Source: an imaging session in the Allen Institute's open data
# A motor cortex neuron that was meant to fetch the water mostly fired when the water arrived

For half an hour, one neuron in a mouse's motor cortex controlled a motorised water port. The brighter its calcium signal, the faster the port slid towards the mouth. The mouse collected water on 123 of 143 trials and got quicker as it went, which looks like an animal learning to command a single cell.

The neuron tells a different story. On most trials it stayed nearly quiet while the port crept forward on its resting glow. It burst mostly as the port came within reach and the tongue came out, when the job was almost done. Two other cells burst with it. On about a third of rewards the neuron skipped its burst, usually with both partners, although the mouse licked just as fast. The session shows a small group of cortical cells that switches on together at the port, and a reward loop that gave this group little reason to change.

## The circuit and the task

Layer 2/3 of motor cortex is a network of excitatory neurons that connect to one another, receive sensory and thalamic input, and feed the deeper layers that send commands to the body. Wiring one of these cells to a reward asks whether the brain can discover which cell matters. In a published version of this task, mice raised the chosen cell's activity within tens of trials while most neighbours changed little. Brief bursts moved the port, mostly in the last second before reward (Daie and colleagues, 2026, bioRxiv preprint).

Here, 25 hand-picked cells were followed 150 µm deep in primary motor cortex of a thirsty, head-fixed, ten-month-old male mouse. Its excitatory neurons made the calcium sensor GCaMP8s, tethered to ribosomes. Such tethering concentrates the signal in cell bodies (Grødem and colleagues, 2023, Nature Communications). The cells also carried a light-sensitive channel, but no targeted stimulation was given.

After about 100 seconds of rest, the task began. A sound opened each trial, and the chosen cell, called the conditioned neuron, had ten seconds to move the port 7 mm. A lick then released water. After a reward, the next trial waited at least three seconds, and until the neuron had briefly gone quiet. The experimenter made the task harder three times late in the session.

Signal sizes below are percentages above a cell's baseline fluorescence. A burst is a rise past 60%, which probably reflects a volley of spikes. All measurements come from this one session in one mouse, whose earlier training is unknown.

## 1. The conditioned neuron bursts at the end of the journey

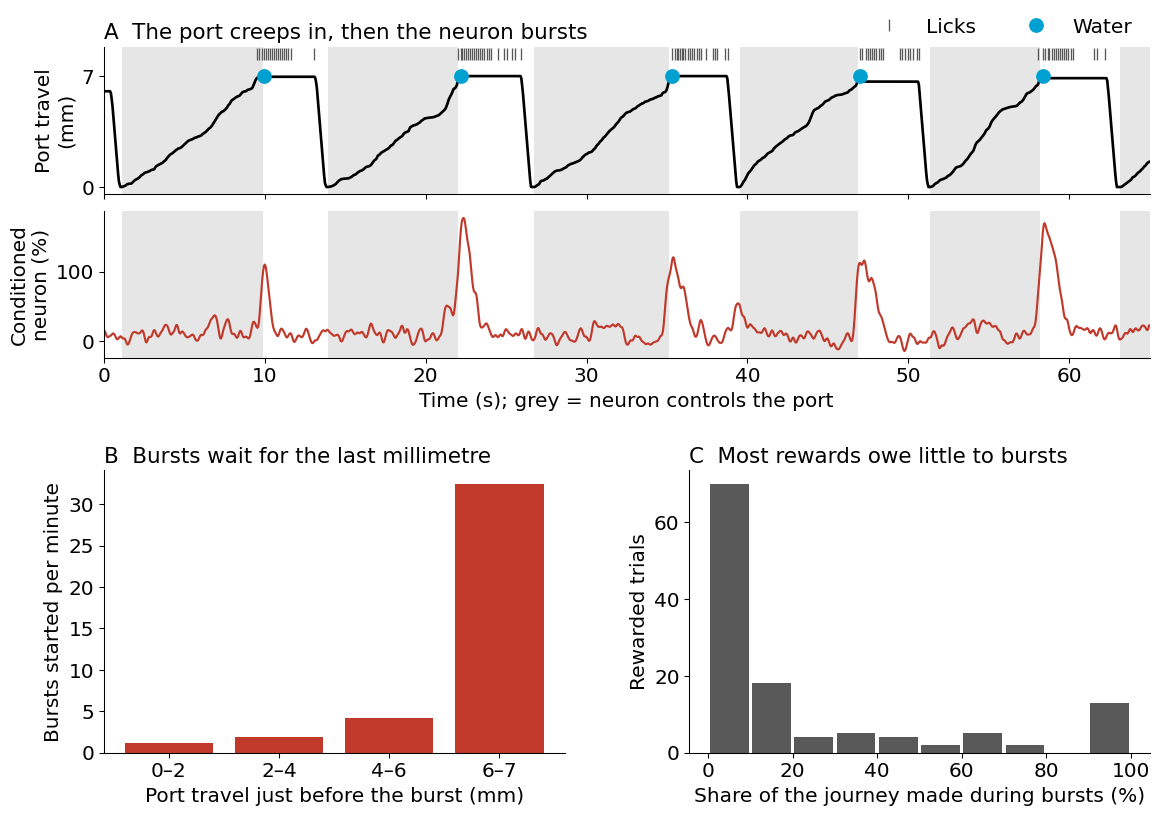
The conditioned neuron was least active when its activity was useful. It spent 5% of its time bursting while it controlled the port, 31% between trials and 17% during the rest beforehand. Of all its burst fluorescence during the task, 86% came when it could no longer move the port.

Its bursts were nonetheless well timed (panel A). Of 105 bursts, 64 began within a second of water delivery, a window covering only 14% of the session. On slow trials a typical burst began 0.3 s before the water, at about the first lick, and peaked 0.2 s after the water.

Some of this is built in, because any burst pushes the port home and so tends to end the trial with a reward. But the port's position before a burst predicted the burst. Over the first 6 mm the neuron started 2.4 bursts per minute. In the last millimetre it started 32 (panel B). The jump was similar early and late in a trial, so nearness mattered more than time spent waiting.

Failed trials show that water was unnecessary. On five misses the port stopped just short and the mouse licked at it anyway. The neuron burst on all five, with no water delivered. It burst at the end of none of the other 15 misses, which drew two licks at most.

The likely cause is input that accompanies the animal's response to a reachable port. That could be a movement command or the touch of the port itself.

## 2. The resting signal does most of the work

The port began to move at a brightness about equal to the neuron's resting level. Flickers above that level, mostly measurement noise, pushed it forward, and flickers below never pulled it back. Between bursts the signal was above this threshold 59% of the time, and the port crept at 0.84 mm per second, enough to arrive before the deadline. During bursts it moved at 3.0 mm per second.

Bursts supplied only 22% of the distance covered on rewarded trials. On 54 of the 123, there was no burst at all before arrival. Only 22 trials were burst-driven, meaning that bursts supplied more than half the journey (panel C above). These took a median of 2.4 s, against 7.2 s for the 101 creeping trials. The last second before arrival typically held just 18% of the travel, unlike the published pattern.

A simulated cell with the same slowly changing resting brightness and the same measurement noise, but no bursts, would have succeeded on about 111 of the 143 trials. Without the noise it managed only about 30. The resting brightness may include sparse spikes too small to resolve. Even so, the mouse could get most of its water by waiting, which probably left only a weak teaching signal for bursting earlier.

## 3. At the port, three cells usually fire together or not at all

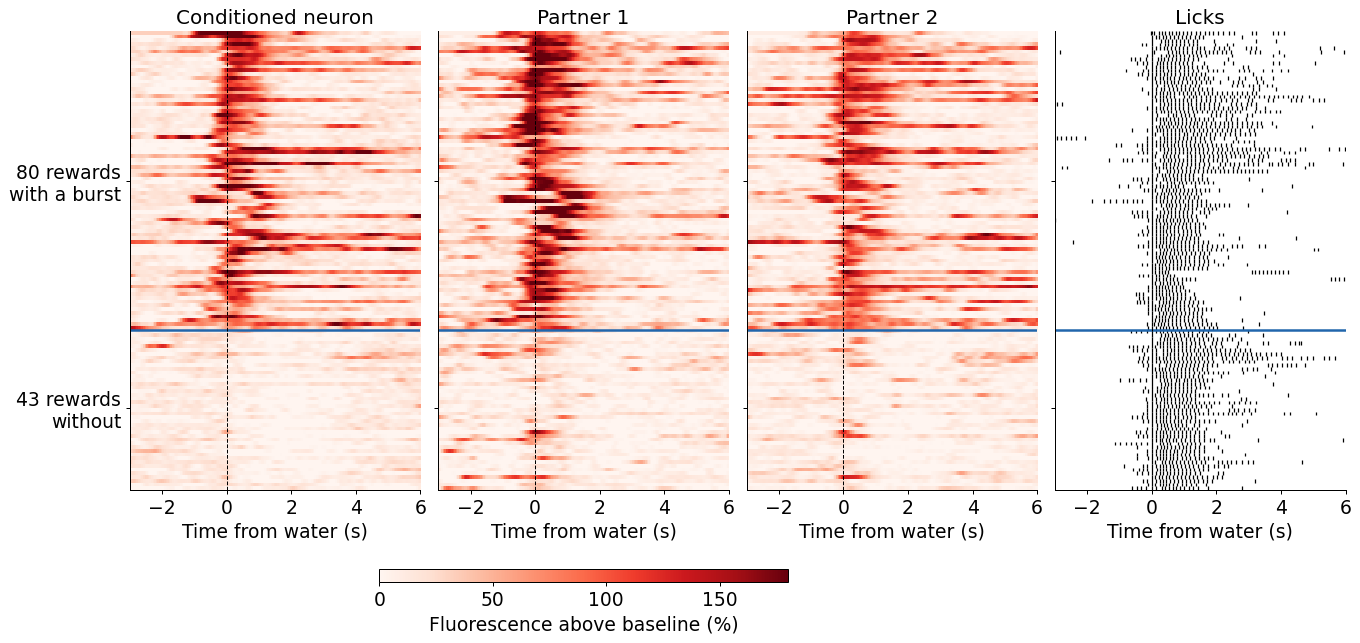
Each row in the figure is one reward, in session order within each group. The conditioned neuron burst at 80 rewards and skipped 43. There was little in between: its median peak was 143% in the first group and 20% in the second.

Two partner cells made nearly the same choice. The first fired on 79 of the 80 rewards with a burst and on 10 of the 43 without. The second fired on 75 and 8. All three cells fired, or none did, on 104 of 123 rewards. Shuffling each cell's responses among neighbouring trials gave 59 on average and never more than 74. The first partner typically rose about 0.1 s ahead of the conditioned neuron, though its larger signal may exaggerate that lead.

Licking did not explain the choice. The mouse made 7.7 licks in the first second after water when the neuron burst and 8.0 when it did not. Brisk drinking therefore went ahead with all three cells quiet. Nor were they one cell counted three times, since their moment-to-moment measurement noise was independent. Sideways brain motion was about a micrometre on both kinds of trial, and bursts were of similar size at either extreme of focus.

The agreement was looser away from the water. The first partner burst 117 times at other moments, and the conditioned neuron joined only 66 of these. That partner also fired on six of the 15 misses that ended with the neuron quiet.

Some grouping was there before the task. At rest, when the conditioned neuron burst only ten times, its correlations with its partners were 0.43 and 0.42, beyond those of any time-shifted comparison. During the task they were 0.69 and 0.76. Two other cells matched it more closely at rest, largely through one ten-second episode, but joined only a minority of its bursts at the port.

Mutual excitation could make a group ignite or fail as a whole. A simpler guess is that all three cells take part in an optional movement, such as a shift of the forepaws or body, that often accompanies the start of drinking. Movement-related activity is widespread in the mouse brain and strong in motor regions (Wang and colleagues, 2025, Nature Neuroscience). No video was available to decide between these ideas.

## 4. The group sometimes stays on, and spills into the next trial

Most episodes of bursting lasted a few seconds or less, with a median of 2 s. Sixteen lasted more than 5 s, and the longest ran for 15 s. These long episodes made up half of the neuron's active time. Both partners took part and stayed raised during pauses in licking. The fluctuating plateaus far outlasted an ordinary burst, so they imply continued firing.

After 21 rewards the conditioned neuron was still bursting two to four seconds later. Because the next trial waited for quiet, the pause then stretched from a median of 4.3 s to 8.0 s. Yet the neuron often resumed as soon as the trial opened. The next trial was burst-driven in 9 of these 21 cases, compared with 9 of the other 102. In 13 of the 22 burst-driven trials, the neuron was already bursting within half a second of the start.

Many of the most impressive trials thus look like the tail of an earlier episode. They brought no overall gain: the median time from one reward to the next was 14.5 s after prolonged firing and 11.8 s otherwise. A sustained bout of fidgeting or grooming would produce this pattern, though that is a guess.

## 5. Performance improves while the bursts fade

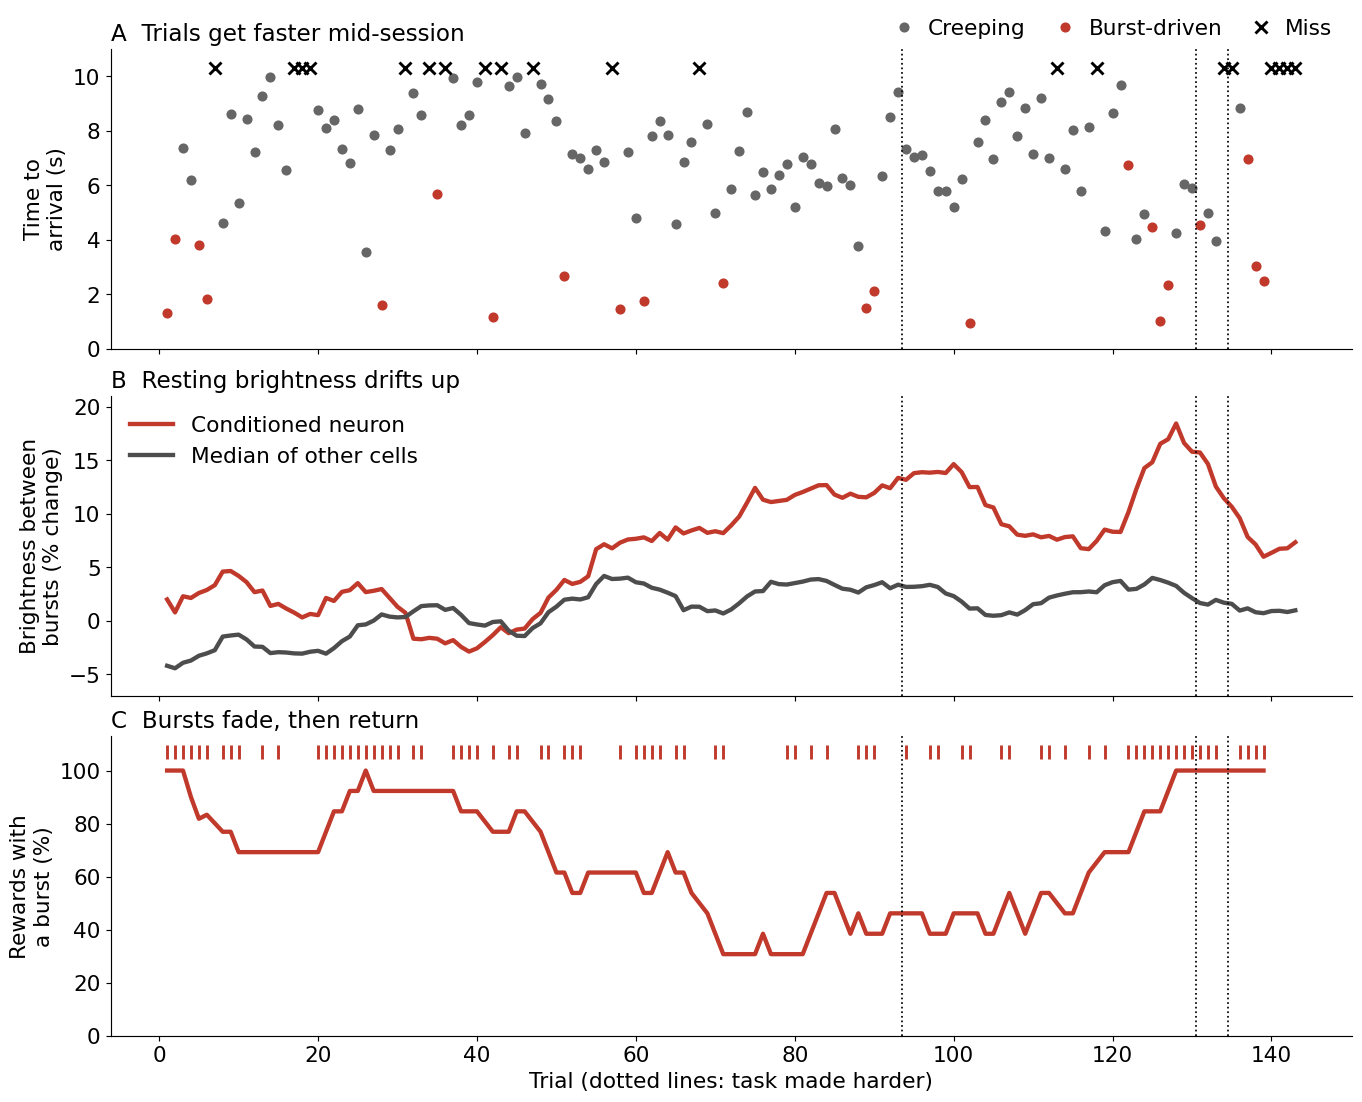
The rules were constant over the first 92 trials. From the first half of that stretch to the second, successes rose from 37 to 43 of 46, a change that could be chance. Median trial length fell more convincingly, from 8.3 to 6.8 s.

The conditioned neuron did not burst more to achieve this. Its time spent bursting during trials went from 4.9% to 3.9%. The share of rewards accompanied by a burst fell from 84% to 49%, and both partners dropped out in parallel. The remaining bursts were no smaller, so the group fired less often without weakening.

What rose was the neuron's brightness between bursts, by 8% (panel B). With the threshold so close to rest, that sped the creep from 0.73 to 0.95 mm per second. The brightening was as large between trials as within them. It also appeared in 20 of the 25 cells, with a median of 5%, and the conditioned neuron ranked only sixth. Optical drift or a general change of state fits this better than learning aimed at one cell, although a small rise in steady firing cannot be excluded.

One late stretch argues the other way. From trial 122 the neuron burst at all 16 remaining rewards. Eight of the 18 trials from there to trial 139 were burst-driven, compared with 14 of the first 121. This could be the beginning of real control. It was not an immediate answer to the harder rules, since it began 28 trials after a 9% cut in port speed and before the two deeper cuts. With speed finally 40% below its starting value, the mouse succeeded on four of nine trials. On the last four the neuron did not burst and the port never arrived. A passing spell of restlessness would explain the revival equally well.

## 6. Other cells follow the approach and hand over at the port

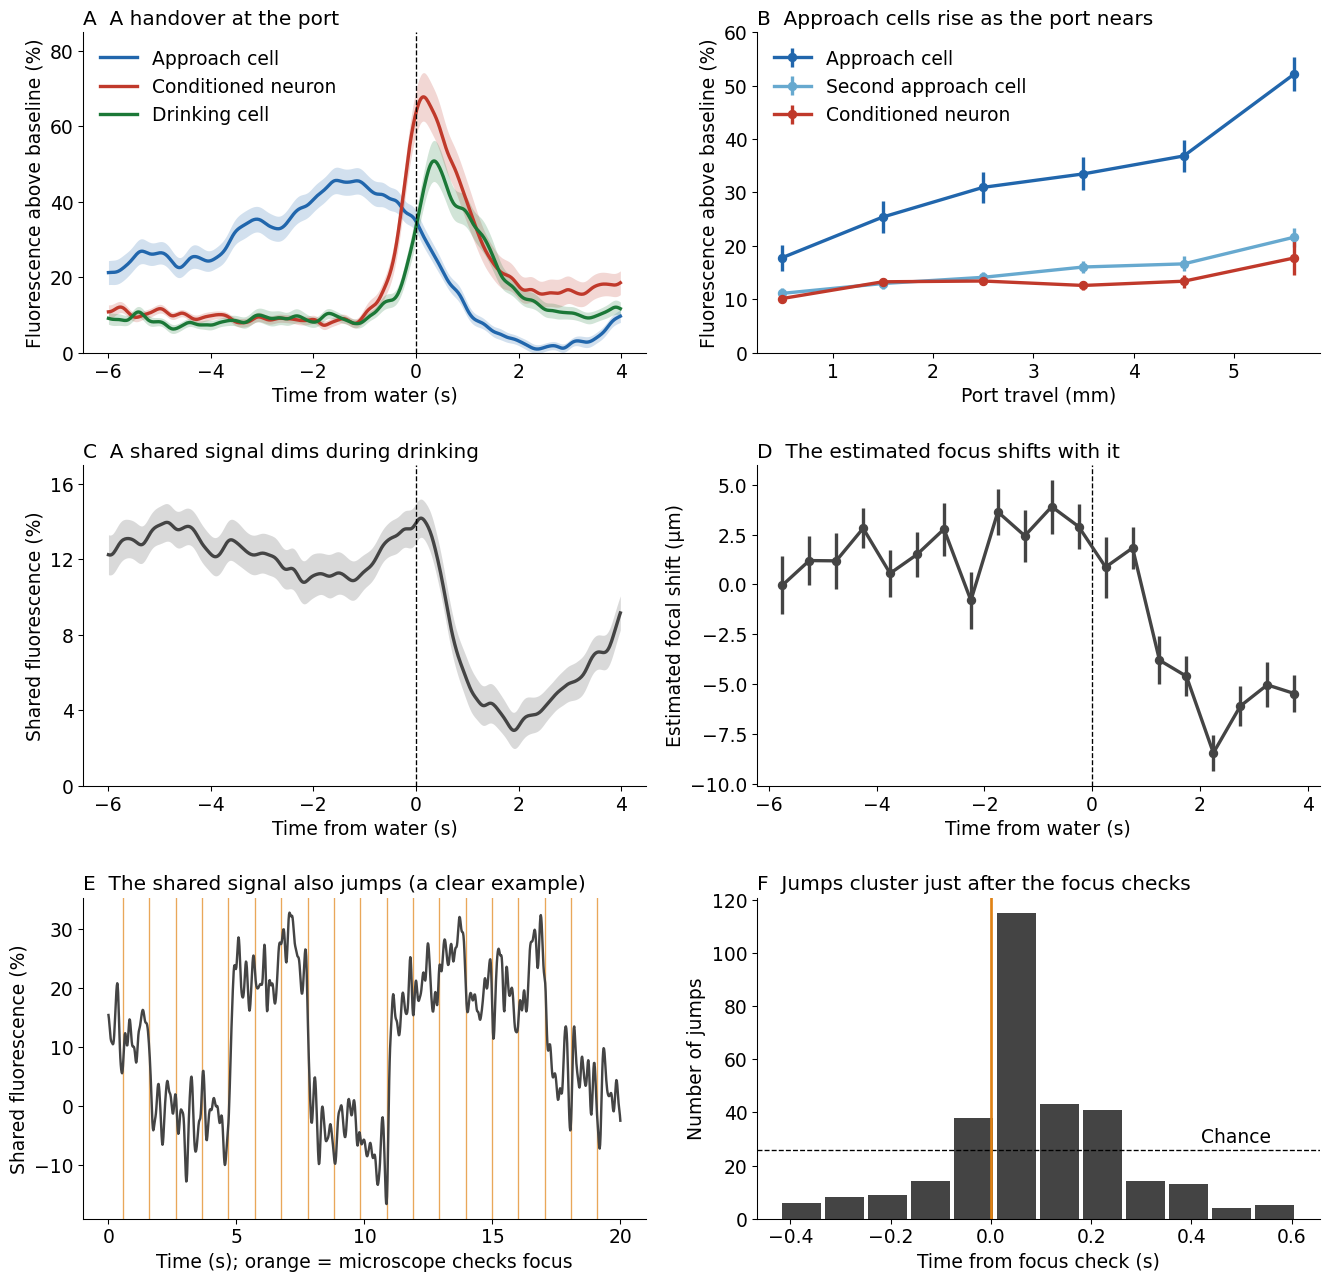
While the conditioned neuron waited, other cells were active. On creeping trials, the clearest approach cell climbed from 18% in the first millimetre of travel to 52% near the end (panel B; bands and bars show standard errors). It peaked about 1.5 s before water and fell to 2% two to three seconds after. On misses, when no water came, it was still at 20% at the same delay after the deadline. A second cell did much the same on a smaller scale.

Position and elapsed time were hard to separate. With the shared signal described below discounted, position explained 10% of the stronger cell's fluctuations and time about 6%, a slim margin. Most of its activity was therefore unexplained, and the smooth ramp is an average of irregular events. These cells may carry whisker input from the advancing port, or preparation to drink.

The stronger cell's activity before water doubled over the first 120 trials, from 29% to 58%, then fell to 28% when the bursting group revived. That might suggest that the two inhibit each other. But once the slow trend was set aside, approach activity did not predict whether the next burst would occur. Both may instead reflect a slow shift between attentive waiting and a more active state.

A further cell rose just behind the conditioned neuron and peaked 0.35 s after the water (panel A). This drinking cell responded whether or not the conditioned neuron burst, averaging 41% and 31%, and their response sizes were nearly unrelated (correlation 0.09). It also fired in three of the five dry licking bouts. Arrival at the port therefore recruits at least two separable signals in this patch of cortex.

## 7. Half the cells show no task response beyond a shared signal, which also moves the port

Many cells brightened and dimmed together. This shared signal, measured in four cells with few large events of their own, fell from 12% during the approach to 4% during drinking (panel C above). That could be read as cortex being inhibited by reward. However, the microscope's rough estimate of focal depth shifted by about 8 µm at the same time (panel D) and tracked the signal across the session, with a correlation of 0.57. Movement of the brain through the focal plane is a known source of false activity (Ryan and colleagues, 2020, Journal of Physiology). Background fluorescence or real shared activity may contribute too.

Apart from this dip, the signal carried the mark of the microscope itself, which checked its focus about once a second. Of 310 abrupt jumps, typically about 20%, 193 came within a quarter of a second after a check, where chance would put about 75 (panels E and F). Nearly all of these opposed the focus error just measured, so they were probably automatic refocusing.

Taken at face value, 17 of the 25 cells responded to some phase of the task. With the shared signal discounted, eight rose at arrival, five of them strongly. Three favoured the approach, one rose as a new trial began, and one was ambiguous. The other 12 had no reliable task response, though they typically produced 20 to 30 large events each. Because the cells were hand-picked, these fractions describe this sample only.

The shared signal reached the reward loop. Between bursts, the conditioned neuron's brightness followed it with a correlation of 0.72. On 58 nearly burst-free trials, the port's speed could be predicted from those four other cells (rank correlation 0.63, or 0.59 without slow drift). After an upward jump at a focus check, the creep sped from 0.59 to 0.93 mm per second. After a downward one it slowed from 1.03 to 0.67. The microscope, as well as the neuron, was steering the port.

## What the session says about the circuit

In this patch of layer 2/3, different cells mark different stages of getting water. Some build up as the port nears, a small group fires together when it comes within reach, and another cell accompanies drinking. The group's responses at the port are close to all-or-none, can persist for many seconds, and come and go over minutes while the first second of licking stays the same.

The conditioned neuron belonged to that group from the outset. Its bursts landed within a fraction of a second of water again and again, yet over the first 120 trials they became rarer and did not move into the waiting period. One reading is that closeness to reward does not by itself strengthen a cortical pattern, and that the pattern must also change the outcome. A single session cannot establish this. The test would be to raise the threshold above the resting glow and see whether the same three cells begin to fire while the port is still far away.

